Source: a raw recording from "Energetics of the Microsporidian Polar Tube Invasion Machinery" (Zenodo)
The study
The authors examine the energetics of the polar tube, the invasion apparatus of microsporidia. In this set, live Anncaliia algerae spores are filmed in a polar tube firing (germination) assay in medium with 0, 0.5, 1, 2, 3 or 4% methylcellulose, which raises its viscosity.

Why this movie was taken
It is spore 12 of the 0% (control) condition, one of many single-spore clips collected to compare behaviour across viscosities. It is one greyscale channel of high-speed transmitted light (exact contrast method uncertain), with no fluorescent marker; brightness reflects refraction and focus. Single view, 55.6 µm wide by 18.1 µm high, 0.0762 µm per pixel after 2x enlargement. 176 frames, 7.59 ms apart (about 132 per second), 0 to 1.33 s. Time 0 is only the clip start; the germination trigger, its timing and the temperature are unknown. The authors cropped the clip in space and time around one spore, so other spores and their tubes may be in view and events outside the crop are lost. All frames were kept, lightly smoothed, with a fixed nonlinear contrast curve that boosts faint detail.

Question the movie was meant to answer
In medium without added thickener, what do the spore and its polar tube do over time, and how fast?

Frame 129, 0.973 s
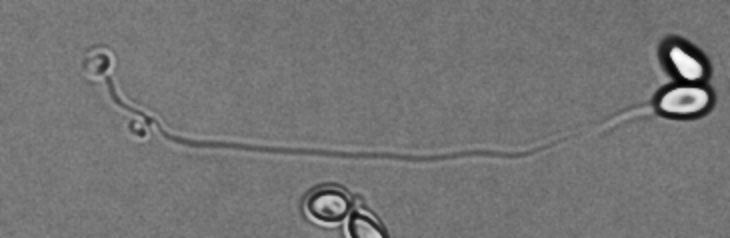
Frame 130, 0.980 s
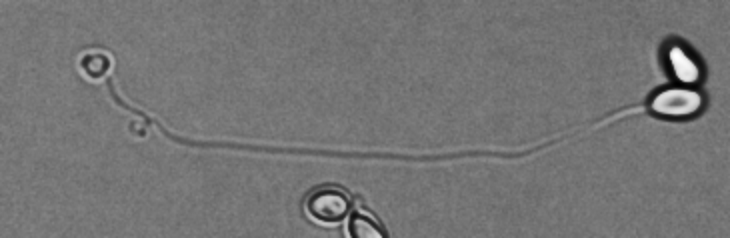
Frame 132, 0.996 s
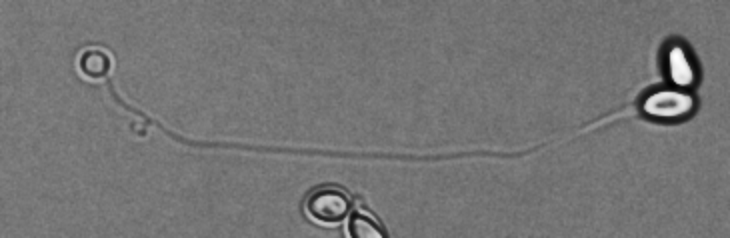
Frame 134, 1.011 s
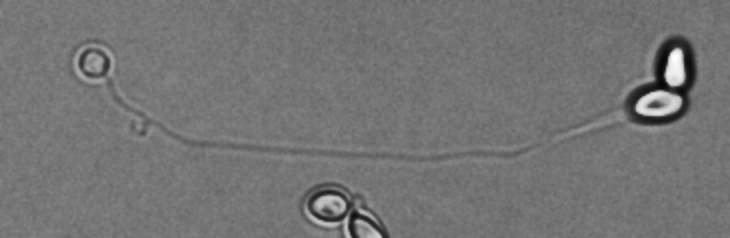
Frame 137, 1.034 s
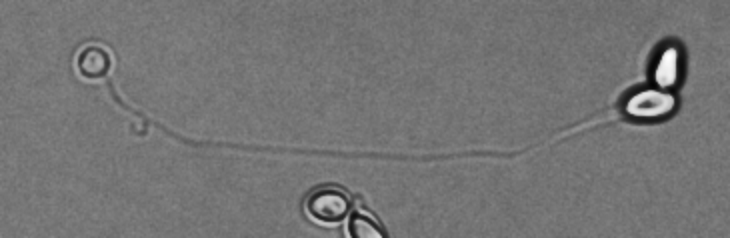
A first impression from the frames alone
After the droplet appears, the spore is hauled toward its own tube with a fast start and a long decaying tail. Seen: the spore is stationary during the whole of tube extension. From about 0.965 s it moves roughly 4 µm tube end first, fastest in the first 50 ms and then decaying to near zero by 1.33 s, dragging a second spore with it. The pull continues after the shaft has stopped fading and the droplet has nearly stopped growing. Known: polar tubes shorten after sporoplasm release. Inference: extension under pressure stores elastic strain in the tube wall, and this is released when the tube opens, so the motion may act as a readout of tube tension. The drag on two spores could set the decay time.

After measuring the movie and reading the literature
Emptying polar tube shortens and drags its spore
In one filmed microsporidian spore, once the contents had left through its thread-like tube, the spore and a stuck neighbour were dragged toward the tube, the fired spore by about 4 micrometres, in bursts rather than a smooth glide; two other emptying spores moved less.

What could not be tested comes first. The idea that spore motion reads out elastic tension needs decay times at several viscosities, matched single and paired spores, and a cut tube. The only high-viscosity clip opened ends as its tube empties, and there is one pair. Cause is therefore inferred.

What is seen is firm in the main movie. The fired spore moves under about 0.05 µm through frame 124, then is hauled 4.26 µm toward its tube, peaking at 76 µm/s, while a nearby unattached reference shifts at most 0.023 µm. A touching neighbour is dragged 2.96 µm and turns about 88°.

The pull goes with emptying. It begins one to three frames after the droplet appears; when the shaft has stopped fading the spore has made 63-74% of its journey, and the rest follows. All three tubes that emptied with film afterwards show motion toward the tube, two clearly: 4.26 and 0.85 µm. The third, 0.17 µm in spore 14, is no bigger than the 0.17-0.22 µm shifts in two fired spores that released no droplet in view, although its own reference was steadier and its tube bends straightened.

The 'decaying tail' is only roughly right. The curve is not exponential and advances in bursts that coincide with neighbour rotation (r about 0.95). Spores had been dried on glass, so intermittent unsticking is natural, but the contact prevents a causal reading. Water drag as the timekeeper looks unlikely, on a rough estimate with assumed values.

In this one movie the stretch beside the spore shortened by about a third (13.1 to 8.9 µm; the trace overstates both ends slightly) while the middle 25 µm kept its length and path. Local contraction, sliding along a held track, or re-entry into the spore all remain open. Tilt is an unlikely source, since it would need the spore to rise 9-10 µm and blur. Cropping hides anything after 1.33 s, and no averaging produced the spore track. Spore 14 speaks against strong recoil as a rule: its tube was free enough to straighten but its proximal path shortened about 1.5%.

Tube shortening after cargo release is known. Jaroenlak et al., opened, measured 3% in this species and cite an unread 1992 report; a review repeats it; another study proposes a wall that stretches with cargo and recoils. The source paper, as searched, treats extension only. What is left as new is a finely timed single example with localised shortening.

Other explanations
(a) Fluid drag on two spores sets the decay time: about 10%. For: fast start, slow tail. Against: bursts and non-exponential curve. A hand estimate from assumed sizes (drag about 0.07 pN·s/µm with tau 57 ms gives about 1.2 pN/µm, a wall modulus of a few kPa) looks too soft; it is not a measurement. Lone spore 8 moves more slowly than the pair, which speaks against load alone but has different anchoring.
(b) Internal drainage or wall viscoelasticity sets the time course: about 35% as main factor. For: 63-74% of travel overlaps the fade and droplet growth. Against: the rest follows the fade.
(c) Tube slides back into the empty spore: about 15%; the local loss with a fixed middle path permits it. Jaroenlak et al. argue against it for E. hellem, not for A. algerae.
(d) Whole tube slides along a fixed track: about 10%; a featureless shaft cannot exclude it.
(e) Drift or focus artefact: <2% in the main movie, where references are still; not negligible for the 0.17 µm of spore 14.
(f) Jet reaction: <2%, low Reynolds number, motion is toward the outflow.
(g) Projection: tilt at constant tube length would need the spore to rise about 9-10 µm, which would blur it; it stays sharp. About 2%.

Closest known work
PMC7526891 (Jaroenlak 2020, opened) is nearest: tube shortening after cargo ejection, 3% in A. algerae, 24% in E. hellem, 5% in E. intestinalis at 3 s; distributed along the tube in E. hellem, not retraction into the coat, segments contracting at different times; wave amplitude falls as cargo emerges (citing Frixione 1992). Same process, same species. Left as new: a frame-by-frame course of spore displacement and shortening confined to one stretch, each measured in one movie.
Frixione 1992 (not openly available, not read): cited by Jaroenlak as the earlier report of A. algerae shortening; it may contain more of this.
PMC10931468 (opened): V. necatrix tube shortens after cargo emergence; wall proposed to stretch with cargo and contract afterwards ('mechanical recoil'). Essentially the same elastic idea.
PMC10468886 (review, opened): tube elongates, then rapidly shortens once sporoplasm is released.
PMC10381864 (review, opened): PTP1 tensile strength and elasticity only.

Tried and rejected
Automatic droplet radius failed on many frames and was refitted (early frames still unreliable). First spore segmentation lost the pair, replaced in a check. The generic tracker failed for the 4% clip and stretches of spores 8 and 14; 8 and 14 were re-measured. X-shift of tube features was informative only at x=390-500. Decay versus methylcellulose was not fitted. The 2% and 3% clips were not opened (five-movie limit). Spore 8's last frame shows a sudden change of tube shape, not explained.

